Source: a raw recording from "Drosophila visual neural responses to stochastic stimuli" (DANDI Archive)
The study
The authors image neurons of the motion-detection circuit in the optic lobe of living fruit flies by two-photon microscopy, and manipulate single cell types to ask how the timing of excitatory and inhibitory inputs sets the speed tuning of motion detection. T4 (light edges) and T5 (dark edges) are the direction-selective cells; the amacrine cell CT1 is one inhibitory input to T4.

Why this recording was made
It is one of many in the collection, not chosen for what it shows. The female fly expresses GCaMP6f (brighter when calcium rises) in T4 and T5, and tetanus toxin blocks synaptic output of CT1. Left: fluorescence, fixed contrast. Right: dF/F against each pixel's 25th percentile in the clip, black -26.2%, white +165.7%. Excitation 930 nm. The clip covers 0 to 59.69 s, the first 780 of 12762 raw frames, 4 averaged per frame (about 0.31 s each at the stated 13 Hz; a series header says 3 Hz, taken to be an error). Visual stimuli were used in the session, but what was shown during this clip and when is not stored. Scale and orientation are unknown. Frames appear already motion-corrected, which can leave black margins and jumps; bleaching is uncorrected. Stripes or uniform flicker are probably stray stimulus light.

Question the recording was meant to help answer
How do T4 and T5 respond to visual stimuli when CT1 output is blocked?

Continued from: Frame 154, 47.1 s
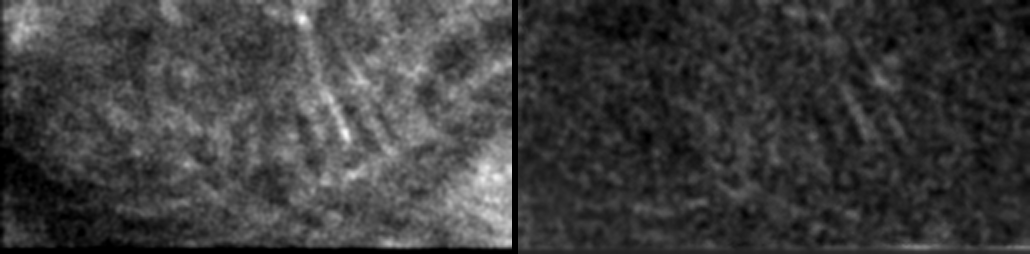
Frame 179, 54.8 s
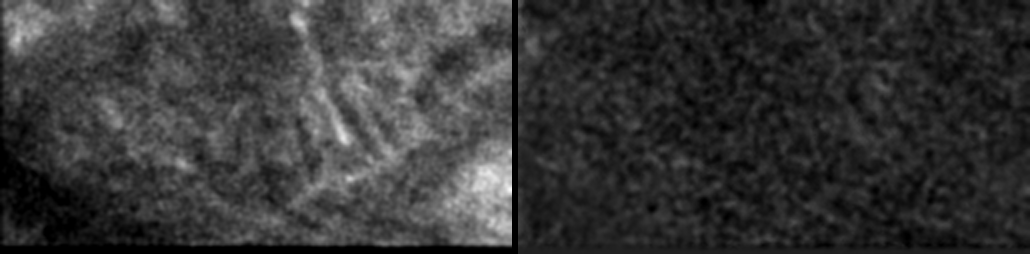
The T4 and T5 population stays mostly near baseline for nearly eight seconds, with two exceptions. At 48.9 s spots at the columns' feet and among them brighten and are gone by 49.2 s, closely resembling the hooked process of 19.7 s. A widened margin and lower-edge fibres accompany them, as they did then, so either the same cells are active again or the tissue has returned to the same position.

The second is a compact neurite tip or terminal at the upper far-side border, more securely calcium. It is flat at 52.3 s, strongly raised in dF/F and raw fluorescence at 53.5 s, then declines stepwise to a weak remnant by 54.8 s. That decline suits GCaMP6f decay, and the isolation suggests one cell or a few. The site lies in tissue that is always bright, near the spots that rose at 7.7 to 8.0, 32.9 and 46.5 s, so repeated excitation is plausible. Paired streaks cross the columns at 53.5 s, so displacement may have added to the onset.

Two weaker far-side spots brighten at 49.5 s and again near 52.0 to 52.3 s, each time with the same widened margin, so they probably mark a recurring tissue position. Other flies are also quiet from about 51 to 56 s, so the tip may be active without a stimulus. Without CT1 output, these neurons can stay largely quiet for seconds.

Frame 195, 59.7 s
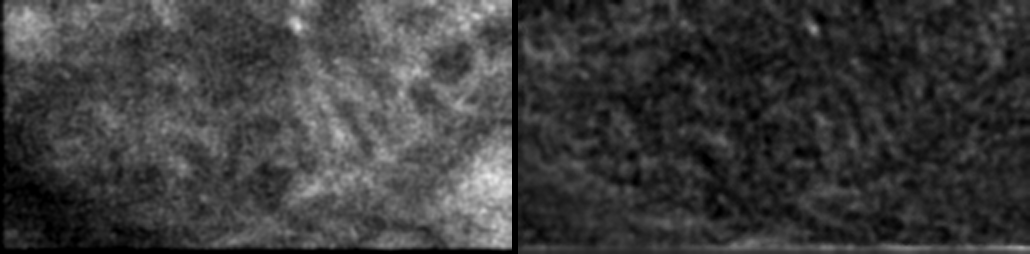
The T4 and T5 population spends these last seconds mostly near baseline, with one probable local calcium rise in far-side neurites at 58.8 s. An elongated spot and the tissue around it brighten there in raw fluorescence and dF/F, after being near baseline at 58.2 s, and fade by 59.4 s. That time course suits GCaMP6f, and the site lies within the far-side band raised at 9.8 and 34.2 s, favouring recurring calcium over a newly arriving neurite. The columns still carry weak paired streaks, so movement may contribute.

The more dramatic change at 57.2 to 57.8 s is the largest displacement of the minute: light and dark pairs border columns and far-side processes alike, a shift of the whole tissue. At 59.1 s a thin fibre crosses the columns' feet again, as at 1.2 s, and by 59.7 s the columns have blurred, suggesting plane changes. The upper far-side tip also brightens again at 55.4 s and fades by 56.0 s, but alongside a thin border fibre, so this second rise is less secure than the one at 53.5 s.

Over this minute, without CT1 output, probable excitation stays intermittent and mostly local, apart from wider episodes near 12 and 34 s; tuning cannot be judged without the stimulus record and matched controls.

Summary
T4 and T5 neurons become direction selective by combining excitation and inhibition from neighbouring visual columns. Here tetanus toxin silences CT1, an inhibitory input to T4 and, with even more synapses, to T5 (PMC6338461), while GCaMP6f reports calcium in both cell types. Two wider episodes stand out: the tissue brightened from 8 s to about a third above its quiet level at 11.4 to 13.2 s, settling after 17.5 s, and again by nearly a third at 34.2 to 34.5 s. Briefer, local rises filled much of the rest: a far-side band (9.8 to 10.5 s), a cluster beside the parallel columns (12.0 to 13.2 s), staggered patches (23.1 to 24.0 s), a compact arbor (34.5 s, decaying stepwise over about a second), and smaller episodes at 42.5, 44.3, 45.5 to 46.5 and 58.8 s. The population was quietest near 6 to 7.5 s, 27 to 32 s and 51 to 56 s. The optic lobe also moved repeatedly, revealing lower-edge fibres (11.4, 34.5, 44.9, 46.2 s) and shifting most at 57.2 s, so some apparent rises are partly or wholly displacement.

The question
The movie gives partial evidence that T4 and T5 still respond to visual stimuli without CT1 output. No stimulus record exists, but other flies of the collection, including two without manipulation and one with a different manipulation, are active from about 8 to 26 s and 33 to 50 s and again from about 57 s. Their dimmest image regions brighten in much the same periods, probably stray stimulus light. This fly follows the same schedule: strongly active area averages about 4% of the field in those periods and 0.3% in the quiet ones. Its field-wide brightness matches the two unmanipulated flies best with no delay. A shared stimulus is therefore the likeliest driver of much of the activity, although stray light adds a few percent to brightness. Rises end within seconds (24.6, 35.4 s), so no runaway excitation is visible. Whether responses are larger, smaller or less selective than normal cannot be judged: the other two CT1-blocked flies differ from this one and from each other, and planes and brightness vary between flies. T4 and T5 cannot be separated. Direction selectivity and speed tuning need the stimulus record and matched flies with CT1 intact.

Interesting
1. Some sites brightened repeatedly: the upper far-side border (8.0, 32.9, 53.5 s), a patch against the columns (23.4, 30.8, 44.3, 45.5 s) and one foot process (22.5, 34.2 s). The border site rose twice near or in the periods when other flies were quiet, so it may be spontaneously active. The foot spots of 19.7 and 48.9 s came with the same tissue position, and the crossing fibre of 15.4 s is a different structure. Confidence is moderate for calcium, low for cell identity. Sparse labelling with volumetric imaging, in darkness and with a logged stimulus, would test this.

2. Active sites peaked at different times at 23.1 to 24.0 s and 33.8 to 34.5 s. A stimulus crossing retinotopic columns could cause this, but the last site in the first series was already raised at the start, which argues against a simple sweep. Confidence is low. Mapping receptive fields, then reversing stimulus direction, should reverse the order if it is visually driven.

3. Calcium candidates and plane shifts sometimes coincided (11.4 to 13.2, 46.2 to 46.5 s). Fly movement might change both brain position and visual activity through behavioural state, or displacement might simply mimic calcium. Confidence is high for movement, low for any state effect. Co-expressing a calcium-insensitive red marker and filming the fly's legs and proboscis would separate these.

